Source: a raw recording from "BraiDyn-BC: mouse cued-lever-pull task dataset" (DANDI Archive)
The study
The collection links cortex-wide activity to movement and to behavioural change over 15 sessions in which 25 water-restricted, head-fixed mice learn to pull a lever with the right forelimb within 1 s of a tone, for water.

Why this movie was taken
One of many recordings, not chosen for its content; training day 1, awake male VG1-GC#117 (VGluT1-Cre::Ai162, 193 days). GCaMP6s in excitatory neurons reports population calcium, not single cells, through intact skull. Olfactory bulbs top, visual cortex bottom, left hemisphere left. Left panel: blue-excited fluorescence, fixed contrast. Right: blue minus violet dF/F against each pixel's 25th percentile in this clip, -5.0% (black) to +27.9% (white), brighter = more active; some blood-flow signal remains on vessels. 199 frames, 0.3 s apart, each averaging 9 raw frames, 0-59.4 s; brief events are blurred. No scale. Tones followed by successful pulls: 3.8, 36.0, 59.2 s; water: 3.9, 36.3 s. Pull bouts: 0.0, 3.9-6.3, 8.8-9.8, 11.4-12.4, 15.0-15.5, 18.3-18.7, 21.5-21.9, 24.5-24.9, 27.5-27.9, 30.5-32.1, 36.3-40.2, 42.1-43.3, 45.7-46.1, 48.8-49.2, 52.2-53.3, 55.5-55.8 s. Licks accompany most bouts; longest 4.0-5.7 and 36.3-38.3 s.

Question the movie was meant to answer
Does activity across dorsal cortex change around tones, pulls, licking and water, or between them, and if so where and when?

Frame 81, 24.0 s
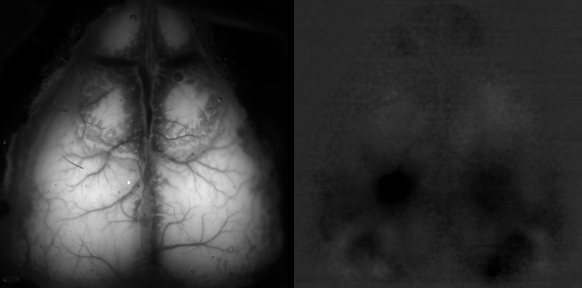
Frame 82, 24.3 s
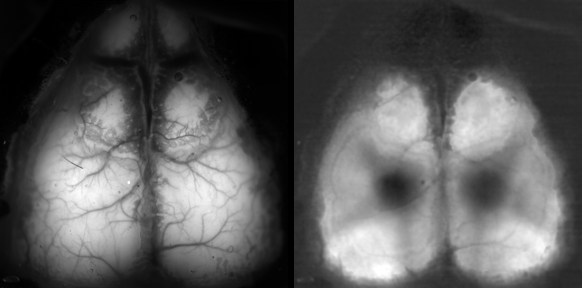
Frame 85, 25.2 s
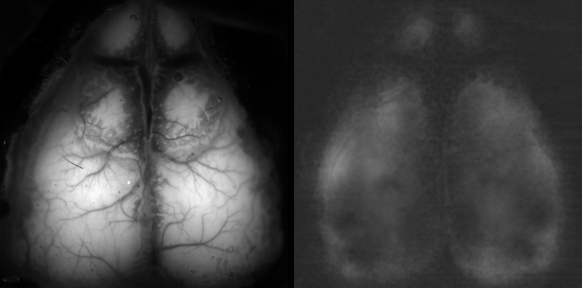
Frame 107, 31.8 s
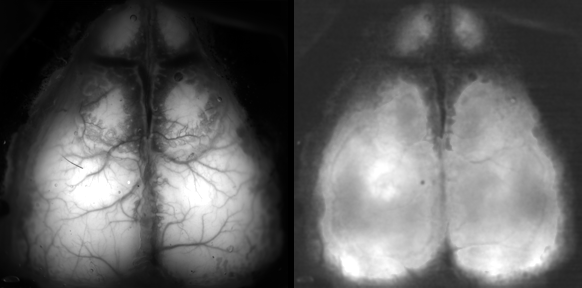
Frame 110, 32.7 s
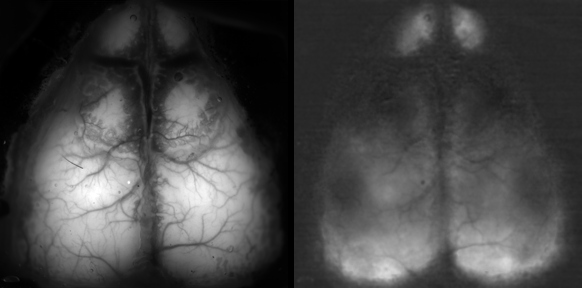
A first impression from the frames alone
One compact limb-trunk module switches sign independently of the rest of cortex, and its neighbour can do the opposite. Essentially the same mirror-placed site is selectively dark at 24.0, 27.0, 30.3 and 59.1-59.4 s, stays a dark hole while surrounding cortex surges at 24.3 s, and is selectively bright in an otherwise quiet cortex at 47.4 s. At 54.3-54.6 s a dark right spot sits just ahead of a small bright one. A fixed location with both polarities looks more like a somatotopic module with its own drive than a shapeless undershoot. Inference: the module may be gated down by local inhibition or loss of tonic postural input while limbs are still, and released with feedback. The blood correction deepens some dips, and an equally still period at 44-46 s had none, so stillness alone is not enough.

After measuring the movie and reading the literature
Likely hindlimb-trunk cortex follows movement and dims at rest
A mirror-image pair of spots on the mouse's cortex, probably the body map for hindlimb and trunk, brightens more than its surroundings when the animal moves and often drops below them when it is still, and in this movie it once stayed behind as a dark hole while the rest of the cortex lit up.

Two mirror-placed spots in the middle of the dorsal cortex do behave differently from their surroundings. Their place fits the hindlimb/trunk part of the body map, but no touch map, limb video, 30 Hz data or interneuron recording was available, so identity and mechanism are untested.

The spots stay in place and vary together across hemispheres (r 0.84). The left is among the darkest 0.2% of inner cortex in 7 of 8 ranked dark frames, the right among the darkest 5% in 5 of 8. At 24.3 s they sit 11 and 9 points below their ring. The dips exist in the blue image alone and the image does not shift; correction deepens most of them by 1-2 points. Some left-spot frames are clipped at the display floor.

Three parts of the first reading fail or shrink. The spots share 90-93% of variance with their ring, so they are not independent. The 47.4 s brightening is the tail of a pull response. The reversed neighbour at 54.3-54.6 s is one-sided and near the spatial noise, and the two sites normally rise together (r 0.82).

Movement explains much of the sign. The contrast rises with the body-movement sensor in all 12 site-movie pairs from 6 movies and 4 mice, and 11 of 12 pass a circular-shift test at its floor of 0.03; the left site of rec_16130915 does not. This high rank is shared with other parts of cortex. Pooled frames fall from +2.4 just after a pull to about -1.8.

Stillness is not sufficient. Only 4 of 15 pulls were preceded by a clear dip; of 12 gaps longer than 2.4 s, 4 dipped and 4 were above zero; gap length did not predict the dip significantly (rho -0.42, p=0.12). Unrecorded leg or posture movement may be the reason, but that is a guess.

Nor are the spots generally spared by surges. They were under-recruited in 24 of 48 fast surges, and in this movie 39% of cortex points were left behind as often; one movie stood out, at 7 of 8 and 5% of points. The 24.3 s hole is thus a striking single event. The spots rose by 6 points while distant cortex rose by 18, which needs no inhibition.

Nine-frame averaging could hide a brief delay, and that frame contains the 24.5 s pull onset. The excerpt's 25th-percentile baseline sets what counts as dark, but cannot make the hole.

The source paper reports that somatosensory areas correlate with pulls and, in the passages I read, does not describe these spots. The nearest paper opened found limb somatosensory cortex the best marker of run versus rest (PMC10986998); another reports a negative phase before self-paced pulls (PMC9671502). What remains new is descriptive and small.

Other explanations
1) Active local inhibition (about 0.1). For: core dips below ring in still periods. Against: core fell in only 4 of 48 fast surges, none of 8 here. Excitatory signal only, so not excluded for the slow dips.
2) Loss of tonic postural input (about 0.35, overlaps the best explanation): could explain why some still gaps have no dip; needs posture video.
3) Haemodynamic or correction artefact (about 0.05 as main cause): dips are in blue alone, implied violet runs the other way; correction deepens them by 1-2 points. Violet was inferred by subtraction.
4) Baseline of the excerpt (25th percentile of this clip; about 0.1 as main cause of the 'dark' label): it sets the zero, and with a gain of 1.2-1.5 a high-gain area looks darkest at rest. It cannot make the 11-point hole.
5) Pre-pull preparation (about 0.15): confounded with time since movement here.
6) Motion or splicing: shift <=0.05 px.

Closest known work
NEAREST: PMC10986998 (opened by passages): cortex-wide calcium imaging, head-fixed mice; anterior forelimb and hindlimb somatosensory areas contribute most to decoding run versus rest. Same: limb somatosensory cortex is the best marker of moving versus still. Differs: locomotion and decoder; the passages read do not describe dark spots. Left as new: only the description of a compact site below its ring at rest, and the single 24.3 s hole.
PMC9671502 (opened by passages): self-initiated lever pulls; limb somatosensory cortex most informative, large limb oscillations, a single negative phase about 5 s before pulls after a 15 s lockout, body movement falling before pulls. Differs: atlas-area averages.
PMC10120783 (opened by passages): S1 most active in steady walking; activation below rest in motorized stopping. Differs: treadmill, cortex-wide nodes.
PMC10097678 (opened by passages): forelimb proprioceptive S1; no hindlimb stillness result found.
PMC8324299, PMC9905016 (not opened, abstracts only): visual/MOs stimulus activity with widespread movement activity; sound-evoked visual cortex activity predicted by small body movements. Leads only.

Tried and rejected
Gap length as predictor of a pre-pull dip: rho -0.42, p=0.12, 4 of 15 below -1. Selective surge sparing as a rule: 24 of 48, 39% of cortex points as often in this movie. My first rank values in a check used the whole grid as denominator; a check gives the corrected ranks. Motion, correction artefact, posterior opposite neighbour rejected. Uniform delay: best lag 0 against the ring (0.95/0.97), 0.79 vs 0.78 at one frame against distant cortex, so a delay of under one frame is not excluded at this time resolution. Most pull onsets have core rising with ring; 24.5 s is exceptional. Averaging 9 raw frames blurs any order within 0.3 s: the 24.3 s frame also contains the 24.5 s pull onset. Ten searches, openly licensed titles and abstracts only, found no paper describing the hole.

